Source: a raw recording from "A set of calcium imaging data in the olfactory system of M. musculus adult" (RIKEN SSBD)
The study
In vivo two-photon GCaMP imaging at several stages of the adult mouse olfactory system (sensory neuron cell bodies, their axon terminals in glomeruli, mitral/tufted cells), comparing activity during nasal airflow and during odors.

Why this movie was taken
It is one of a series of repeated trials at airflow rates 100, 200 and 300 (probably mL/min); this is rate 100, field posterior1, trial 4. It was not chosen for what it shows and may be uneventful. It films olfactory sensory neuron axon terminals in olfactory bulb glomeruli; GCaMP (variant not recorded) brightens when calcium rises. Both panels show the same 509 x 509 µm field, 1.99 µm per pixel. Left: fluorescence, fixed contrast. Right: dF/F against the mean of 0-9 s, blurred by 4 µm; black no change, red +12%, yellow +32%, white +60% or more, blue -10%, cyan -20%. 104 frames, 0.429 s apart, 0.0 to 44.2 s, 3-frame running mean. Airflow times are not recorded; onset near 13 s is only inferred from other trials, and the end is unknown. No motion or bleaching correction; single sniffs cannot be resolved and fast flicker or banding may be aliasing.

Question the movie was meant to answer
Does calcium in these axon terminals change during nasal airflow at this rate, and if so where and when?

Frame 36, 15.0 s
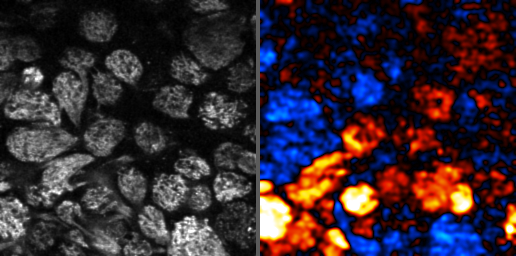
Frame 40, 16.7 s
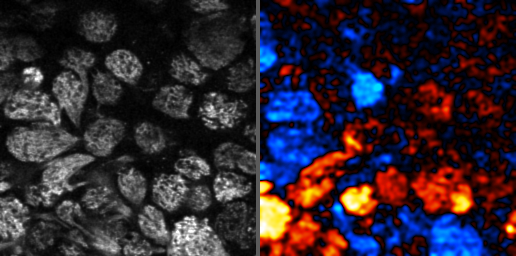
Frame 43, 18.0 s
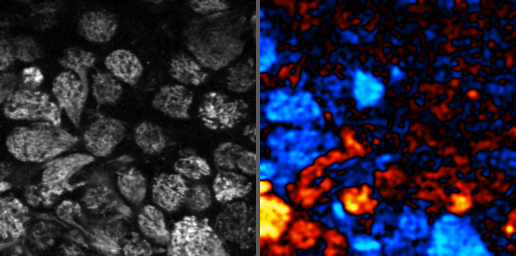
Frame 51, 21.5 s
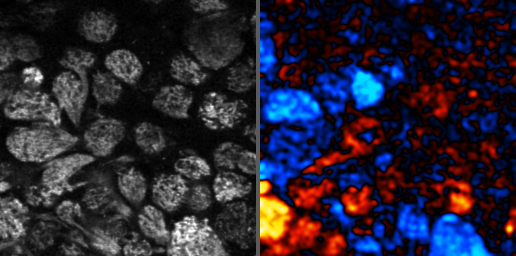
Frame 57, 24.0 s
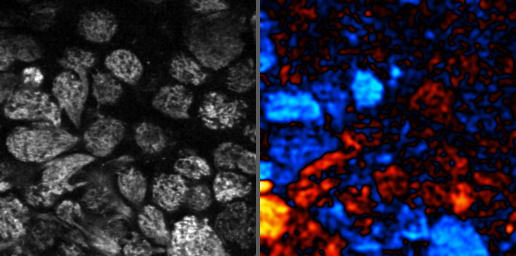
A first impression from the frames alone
Suppressed glomeruli start and recover on different clocks. Seen: the teardrop is already recovering (about -5%) during the plateau at 21.5 s, while its upper neighbour and the round one stay near -14% and -18%. The oval glomerulus beside the brightest bottom one shows a clear fall only from about 17.6 s, some 4 s after onset. After the inferred stop, the round one recovers sooner than the upper neighbour, which needs until about 38 s. Inference: one rigid focus change should give a more common time course, so separate processes may be mixed, such as loss of spontaneous firing, slow receptor-mediated inhibition, and local optics. Slow refilling of resting calcium could explain tails lasting over 10 s.

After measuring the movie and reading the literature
Two airflow-dimmed glomeruli recover at different speeds
When air is blown through a mouse's nose, some clusters of smell-nerve endings lose calcium signal instead of gaining it, and in all six recordings checked, from one field in one animal, one cluster recovered sooner than another nearby; image movement does not explain it, but the cause is untested.

What could not be tested comes first: there is one field, presumably one animal, and no z-stack, drugs, breathing trace or odour-free-air control. Mechanism is therefore open.

In this field of olfactory nerve terminals, airflow brightens many glomeruli and dims a smaller fixed set. The boldest claim kept is narrow: the round glomerulus recovers further than the upper neighbour at 28-31 s in 6 of 6 movies, with or without drift correction. The fuller order, round then big bottom then upper, holds in 5 of 6; 100_1, with its unstable baseline, breaks it. Rank agreement over six regions survives leaving out the movie in which they were drawn (W 0.69, p=0.003), and 62 suppressed tiles chosen without hand outlines give between-trial correlations of 0.45-0.68. A shared course still carries 94-98% of variance, so this is a minority component, mainly in recovery.

Movement is a poor explanation. Lateral shift is about 0.2 pixel or less. On five axes built from planes of different trials, the focus shift is at most a tenth of an axis and predicts about 1% dimming or less, against 10-29% measured. The main movie does show a small onset step on most axes, and no z-stack exists to close the matter.

Several parts of the first reading change. The oval does fall late in 4 of 4 rate-100 movies, but in 3 it first rises 5-10%, and at higher rates it stays positive; it mixes excitation, its own or a neighbour's light, with suppression. Other onsets differ by about 1 s, and their order does not survive correction. The teardrop's early recovery is real in raw data and, with a left-edge glomerulus, appears in 4 of 4 rate-100 movies and 0 of 2 at higher rates. What the teardrop does afterwards depends on the control chosen: fully recovered uncorrected, not recovered corrected. The upper neighbour's return at 38 s is helped by upward drift in this trial. Depth does not predict recovery consistently, with correlations of either sign.

Frame averaging and smoothing blur onsets equally for all regions and cannot give different recovery speeds; drift correction changes absolute times but not round before upper.

Loss of tonic firing, receptor-level inhibition (perhaps by trace odour) and presynaptic inhibition all remain possible causes. The nearest paper opened, PMC6768483, reports mild dorsal suppression of sensory input with air pressure change; what is left as new is the reproducible difference in recovery speed. The probable source, Iwata et al. 2017, could not be opened and may show these traces. This is a modest new case of a known kind.

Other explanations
1. Focus change (about 7% as main cause). Tested on five empirical plane axes: shift at the plateau is at most 0.10 of an axis. Multiplying by each axis's full brightness effect predicts about 1% or less, against falls of 10-29%. Against me: the axes are texture differences between trials, not a z-stack, and 100_4 shows a small step at onset (0.03-0.09) on four of five axes.
2. Lateral motion: shift about 0.2 px or less; dimming of round is multiplicative (texture gain 0.715, mean ratio 0.713). Excluded.
3. Slow drift or bleaching: changes absolute times greatly and decides the teardrop's rank (0.00 left uncorrected, 1.18 corrected). It does not change round before upper.
4. Light from excited neighbours. Oval fit R2 rises 0.71 to 0.90 and 0.48 to 0.78 in two trials but only 0.44 to 0.53 and 0.57 to 0.60 in the others, and fits at 200/300 are poor. Not separable from the oval's own excitation.
5. Presynaptic GABA-B/dopamine inhibition from active glomeruli: possible, about 25%.
6. Trace odour in the air inhibiting some receptors: possible, about 20%.
7. Indicator kinetics alone: unlikely, since neighbours with the same indicator differ several-fold (inference).
8. Suppression depth sets speed: no consistent relation (Spearman -0.60 to +0.43, n=6 ROIs), so neither shown nor excluded.

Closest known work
Nearest opened: PMC6768483. OMP-GCaMP6f widefield imaging of OSN input with clean air and vacuum. Same: air flow or pressure changes OSN glomeruli, and the dorsal bulb shows 'mild response suppression' with pressure change. Differs: widefield, breathing-locked amplitudes; no recovery speed per glomerulus in the passages read. What is left as new: a reproducible difference in recovery speed between individual airflow-suppressed glomeruli.
PMC7335155 (opened): OMP-GCaMP3; inhibitory responses more easily detected in glomeruli than somata. Same: OSN terminals can go down. Differs: odours, no recovery order in passages read.
PMC13116878 (opened): stable basal glomerular activity map, partly airflow-driven, which permits graded decreases. Differs: Twitch-2B, no seconds-scale kinetics.
PMC12506969 (opened): airflow-rate discrimination by mice; background.
PMC6596515: tried, not in the open collection. PMC5676773: abstract only (Drosophila OSN inhibition).

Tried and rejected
- Onset order as a separate clock: W for 20% onset falls from 0.63 to 0.23 (p=0.36) after control correction; half-fall W 0.56 with about 1 s spread. Not claimed.
- Signal at 21 s over minimum, as an order conserved across all rates: W 0.20-0.21. Rejected.
- Left-edge as slowest and teardrop as non-recovering: dropped after a check (3 of 5, and dependent on control choice).
- Recovery independent of depth: dropped, correlations change sign.
- 100_1 early brightening as a focus map: it correlates -0.53 to -0.57 with suppression in other rate-100 trials, which counts towards optics if it is focus. But quiet texture is still then, excited glomeruli start high and suppressed ones low, and frame 1 shows the response pattern. Read as the tail of an earlier stimulus; inference.
- Exponential fits: big bottom 9-82 s, teardrop hits the bound at rate 100. Not used.
- Could processing create it? The 3-frame running mean (1.3 s) and my 5-frame smoothing blur onsets but act equally on all ROIs; a check used unsmoothed windows. ROI averaging, 8-bit frames and fixed contrast cannot give different recovery speeds; 2.7% of big bottom pixels saturate and may understate its fall. Control subtraction does alter absolute times.

